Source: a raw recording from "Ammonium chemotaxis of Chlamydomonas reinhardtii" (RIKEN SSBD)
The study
The swimming green alga is placed in ammonium-free liquid (about 2 mm deep, 10^6 cells/ml) in a 100 mm Petri dish between two 20 mm agarose blocks, one with 21 mM NH4Cl and one with none. A gradient develops by diffusion over 24 h under even white light. Wild-type strains, motility, phototaxis and ammonium-transport mutants and AGG1 transgenic lines were photographed.

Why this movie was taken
It is one of at least three similar recordings of cells grown autotrophically and assayed without acetate. Four dishes are seen from above: left column CC-124 (agg1-), right column CC-125 (wild-type AGG1), going by handwritten tags. Each dish has a block at left and right; which holds ammonium is not marked, and any difference between rows is unrecorded. Green is the algae's own pigment and reflects local cell density, from movement or growth; single cells are not resolved. Frames 1, 2, 3, 5 and 9 are photos at 0.0 (setup, blocks added), 3.0, 5.6, 12.0 and 24.5 h; the others are black. About 240 µm per pixel (estimated). Dishes were cropped, centred, rescaled and tiled, so small shifts remain; exposure, tint and glare vary.

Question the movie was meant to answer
How are cells of each strain distributed relative to the two blocks over about 24 h?

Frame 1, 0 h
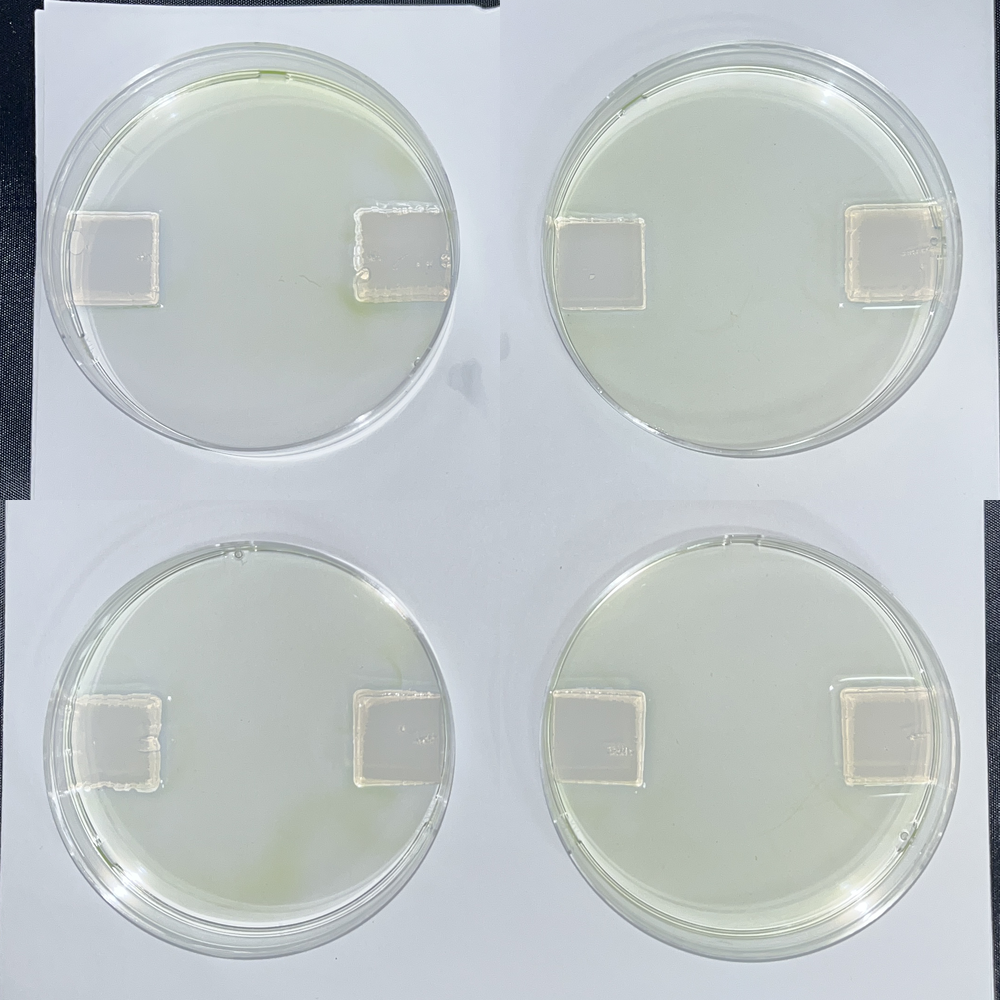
Each dish holds a suspension of Chlamydomonas, a photosynthetic alga that swims with two cilia and can bias its turning toward or away from stimuli. Ammonium is its preferred nitrogen source, taken up by membrane transporters. It is particularly valuable here because CC-124 and CC-125 are known to carry nit mutations that prevent nitrate use. Without acetate, carbon and energy must come from photosynthesis. The experiment asks whether cells gather toward the block releasing ammonium, and whether AGG1 matters. In other work, agg1 cells tend to swim away from light whereas AGG1 cells swim toward it, so light responses could also shape these patterns.

The blocks have just been added, so ammonium has barely left its source; small ions need hours to diffuse even a centimetre. The CC-125 cells are spread almost evenly, leaving both dishes pale green with no clear preference for either block. The CC-124 cells are already patchy: in one dish they are denser along the rim and beside a corner of the right block, and in the other they form a cloud well below that block. These patches probably reflect pouring, block placement, or earlier light-driven gathering, and cannot yet count as ammonium chemotaxis.

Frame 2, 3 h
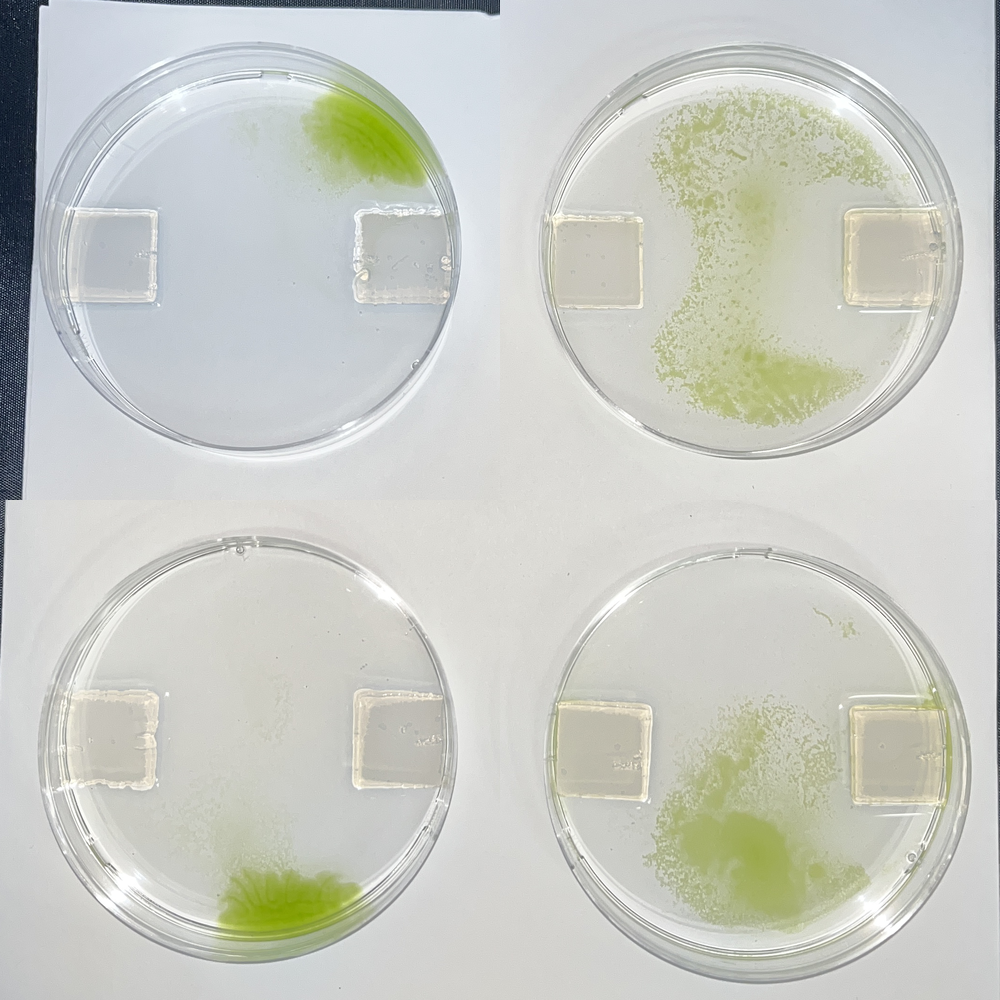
The cells have relocated by swimming. Three hours is too short for growth to build these dense accumulations, and most of the surrounding liquid has cleared, while Chlamydomonas swimming at roughly 0.1 mm/s could cross a dish in under half an hour if steered. CC-124 cells are packed against the wall, on the side above the right block in one dish and at the opposite, lower wall in the other. Both sites lie near their earlier patches, and streaks within the crowds suggest bioconvection by active swimmers. CC-125 cells instead form speckled patches away from most of the wall: a band between the blocks widening at both ends, or a lower-central mass, with a little green trapped behind the right block.

Ammonium has probably diffused only about a centimetre, and neither strain gathers at a block face, so chemotaxis is not evident. Light, which AGG1 is known to influence, is a likelier guide, though its direction is unrecorded. The CC-125 speckling may be cells settling or clumping.

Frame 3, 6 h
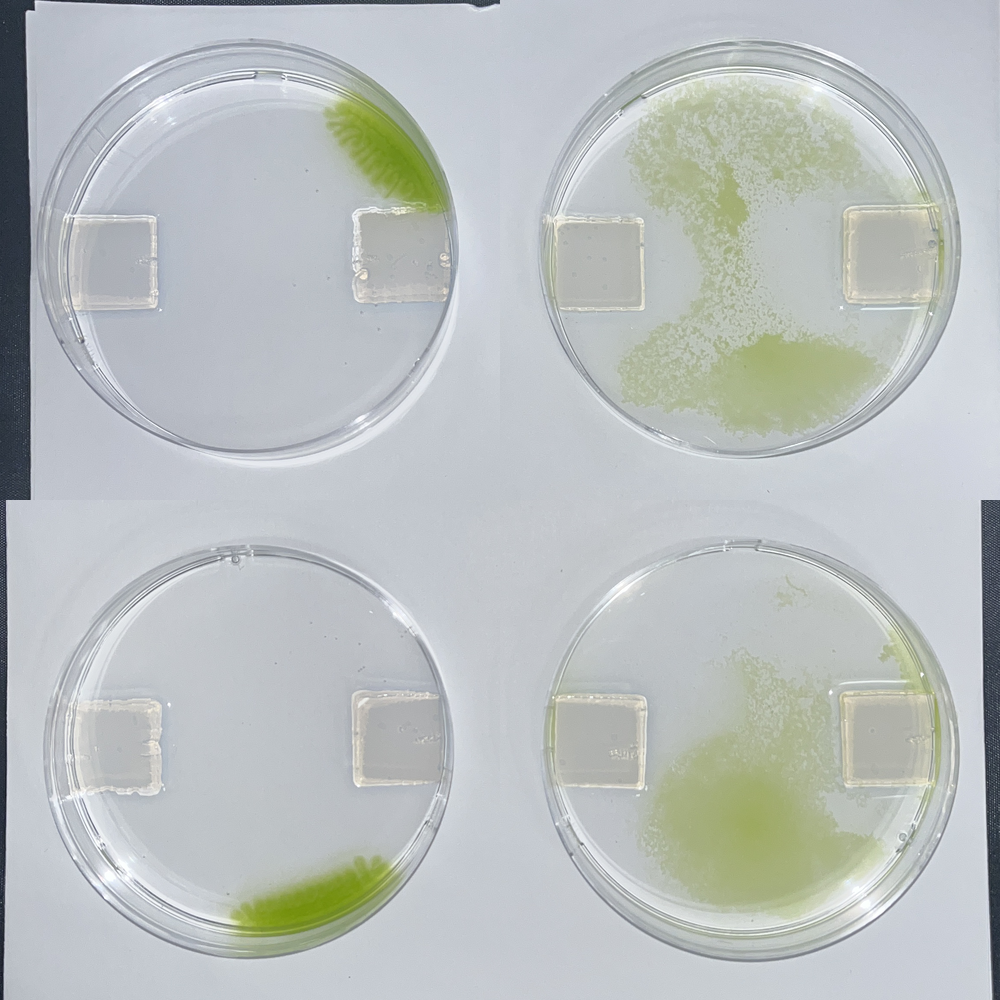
Nearly all visible CC-124 cells have now joined their wall crowds, and the stragglers seen at 3 h are gone. Finger-like plumes run along the upper crowd's inner edge, while the lower crowd has them mainly at its two ends. They strengthen the case for bioconvection: cells are slightly denser than water, so a crowd held at a wall sinks and spreads, and swimmers keep refilling it (shown for light-gathered Chlamydomonas in PMC13014229). These cells are therefore probably still motile. Both crowds have also crept about 6 mm along the wall toward the right-block side, one now touching that block's upper edge. This could be an early ammonium response, but the other remains well away from either block, so a shifting light response fits as well.

CC-125 cells stay dispersed and have rearranged locally. In one dish the band has thinned in the middle and broadened at its ends; in the other a compact mass has smoothed into a diffuse cloud, while cells spread upward along the wall from behind the right block. A thin line of cells now lies behind the right block in the upper dish too. The smooth clouds may be suspended swimmers and the speckled areas settled cells. Most CC-125 cells still favour neither block.

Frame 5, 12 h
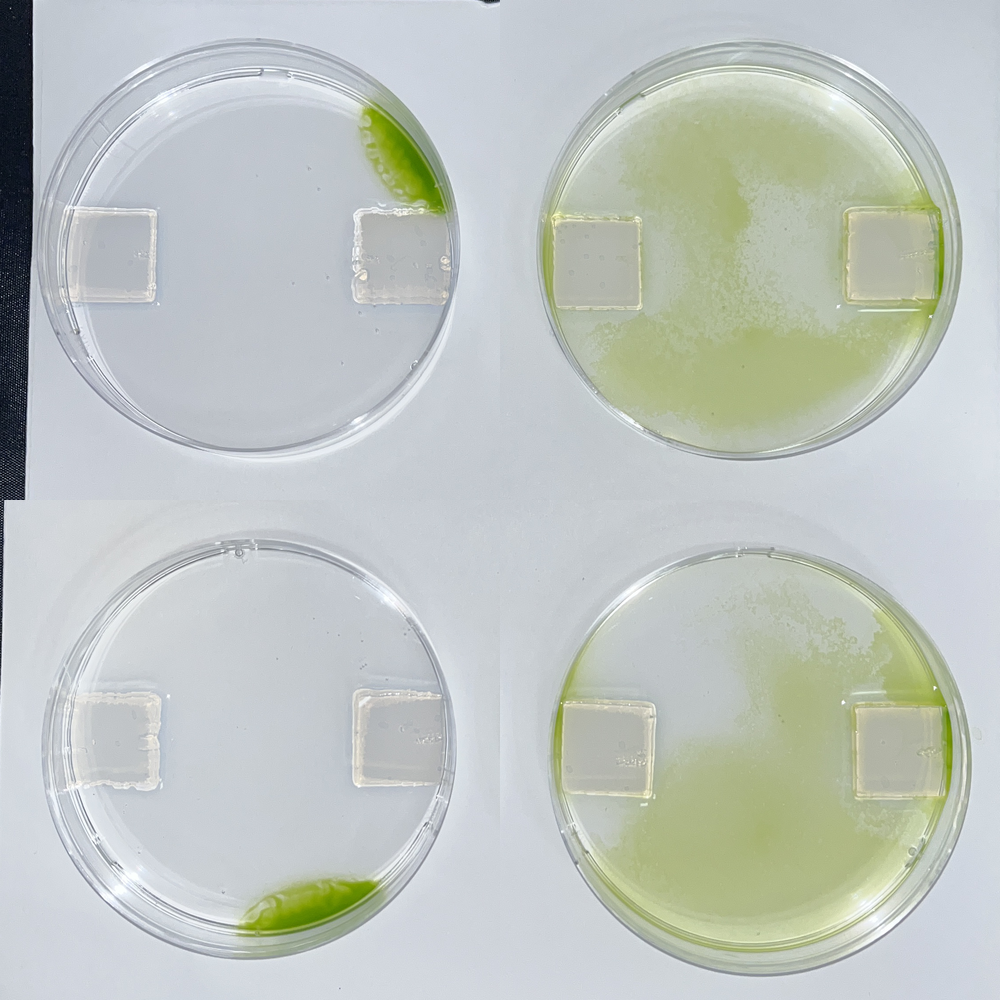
CC-125 cells are spreading through their dishes rather than massing at a source. The clear gaps in their band have partly filled, and the lower dish's cloud has expanded to the wall and toward the right block's inner face. The smoother texture suggests that settled cells are resuspending, although some speckled areas remain. The total pigment signal, judged against the blank paper, has nearly doubled in both dishes since the last photo. Some growth or chlorophyll synthesis is therefore plausible after 12 h of light, but thinning out a dense crowd also exposes more of its pigment.

CC-125 cells now line the wall behind both blocks, more densely behind the right and around its outer corners. This greatly strengthens the faint right-side line already present at 6 h. The bias could reflect ammonium attraction or ammonium-fed growth, but accumulation behind both blocks suggests that light or trapping in the narrow gap contributes.

CC-124 cells have tightened against the same walls, each crowd losing about a third of its area, and their fine plumes have given way to fewer, rounder loops, so swimming probably continues. The lower crowd has stopped creeping rightward, weakening the earlier case for an ammonium response and favouring a persistent light cue.

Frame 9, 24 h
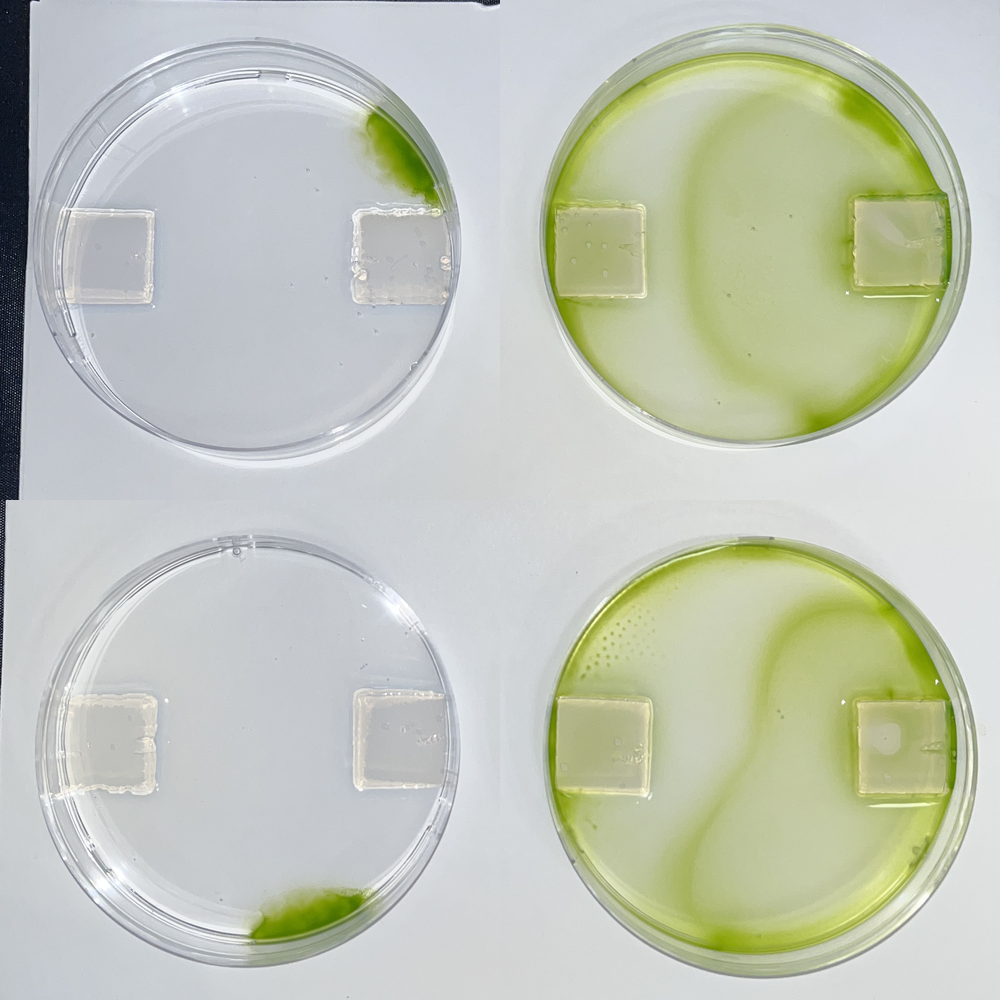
CC-125 cells have reorganised into a continuous swimming population with a dense front between the blocks, perhaps responding to a chemical boundary. In the upper dish the front arcs around the right block about 4 cm from its inner face, with more cells on the block side and dense cells along that block's edges. After 24 h, dilute ammonium could plausibly reach that far, so attraction to the right block is now a stronger possibility. However, the lower front is S-shaped and partly follows the old cloud's edge, and cells line nearly all the wall, including behind the left block. Cells have also turned the areas of both blocks green, leaving clear only small islands, so they have probably slipped beneath the agarose on both sides. Light, oxygen or CO₂ gradients could contribute.

The speckling is gone, supporting resuspension, and regularly spaced dots above the lower dish's left block are probably bioconvection plumes. Growth or chlorophyll synthesis is now well supported, because even most of the thinnest open liquid is greener than the starting suspension.

CC-124 cells remain in their wall crowds, which have shrunk further; their loops have given way to a hazy inner edge, suggesting weaker convection or some settling. Their largely unchanged, differing sites still argue against ammonium as the main guide.

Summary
Chlamydomonas cells redistribute by ciliary swimming, steered by light and probably by chemicals, while photosynthesis supplies their carbon and energy. As the blocks were added (0 h), CC-125 was nearly uniform and CC-124 patchy. By 3 h, before ammonium could have diffused far, CC-124 had cleared most of its liquid and packed against one stretch of wall, at different sites in the two dishes. It crept about 6 mm along the wall by 5.6 h, then stayed there and contracted through 24.5 h. Plumes at 5.6 h, fewer loops at 12 h and hazy edges at 24.5 h suggest active swimming, then weaker convection or settling. CC-125 formed speckled central patches at 3 h that mostly smoothed and spread by 12 h, with cells collecting behind the blocks, faintly at first and densely by 12 h. By 24.5 h it filled the dishes more densely, lined the walls, probably slipped beneath both blocks and formed a sharp front between them, with more cells on the right-block side. Early patterns probably reflect light, while ammonium may have shaped the late CC-125 pattern. Greening of even the thinnest CC-125 liquid supports growth or chlorophyll synthesis.

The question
Partly. The movie shows clearly where each strain collects. CC-124 remains in one wall crowd per dish from 3 to 24.5 h: the upper crowd comes to touch the right block's upper edge, and the lower stays away from both blocks. Most CC-125 cells favour neither block at 3 or 5.6 h, although a thin line lies behind the right block in one dish at 3 h and in both at 5.6 h. That line is much denser by 12 h, and at 24.5 h both dishes are denser on the right-block side of a front. CC-125 also lines the wall behind the left block and greens the areas of both blocks. In two repeat recordings the upper CC-124 dish crowded beside the right block once and the left block once, so its site is not fixed to one side. In other work CC-125 does gather at an ammonium source, and phototaxis-defective strains do so normally (PMC11621555). Here, with the ammonium block unmarked, row differences unrecorded and light direction unknown, neither ammonium chemotaxis nor an AGG1 effect on it can be established.

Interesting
CC-125 forms a narrow dense front by 24.5 h, about 4 cm from the right block in the upper dish but only about 2.5 cm away at block level in the lower. A similar front appears in one of four CC-125 dishes in the repeats. Cells may be tracking a chemical boundary, possibly one sharpened by their own uptake. The front is certain; its cause is not. Swapping blocks, using two blank blocks and measuring ammonium, oxygen and pH across it would test this.

CC-125's speckled patches smooth between 3 and 12 h. Cells may have settled or adhered by their cilia, then resumed swimming; ciliary adhesion is stronger under blue than red light (PMC7759384). Moderately sure of resuspension, unsure of adhesion. Time-lapse microscopy under white and red light would help.

CC-125 greens greatly by 24.5 h while the CC-124 crowds contract to little more than half their 3 h area. Crowded CC-124 cells may be limited by self-shading, CO₂ or ammonium access. Low confidence, because dense crowds hide cell number. Cell counts, chlorophyll assays and gently mixed controls would distinguish crowding from strain differences.

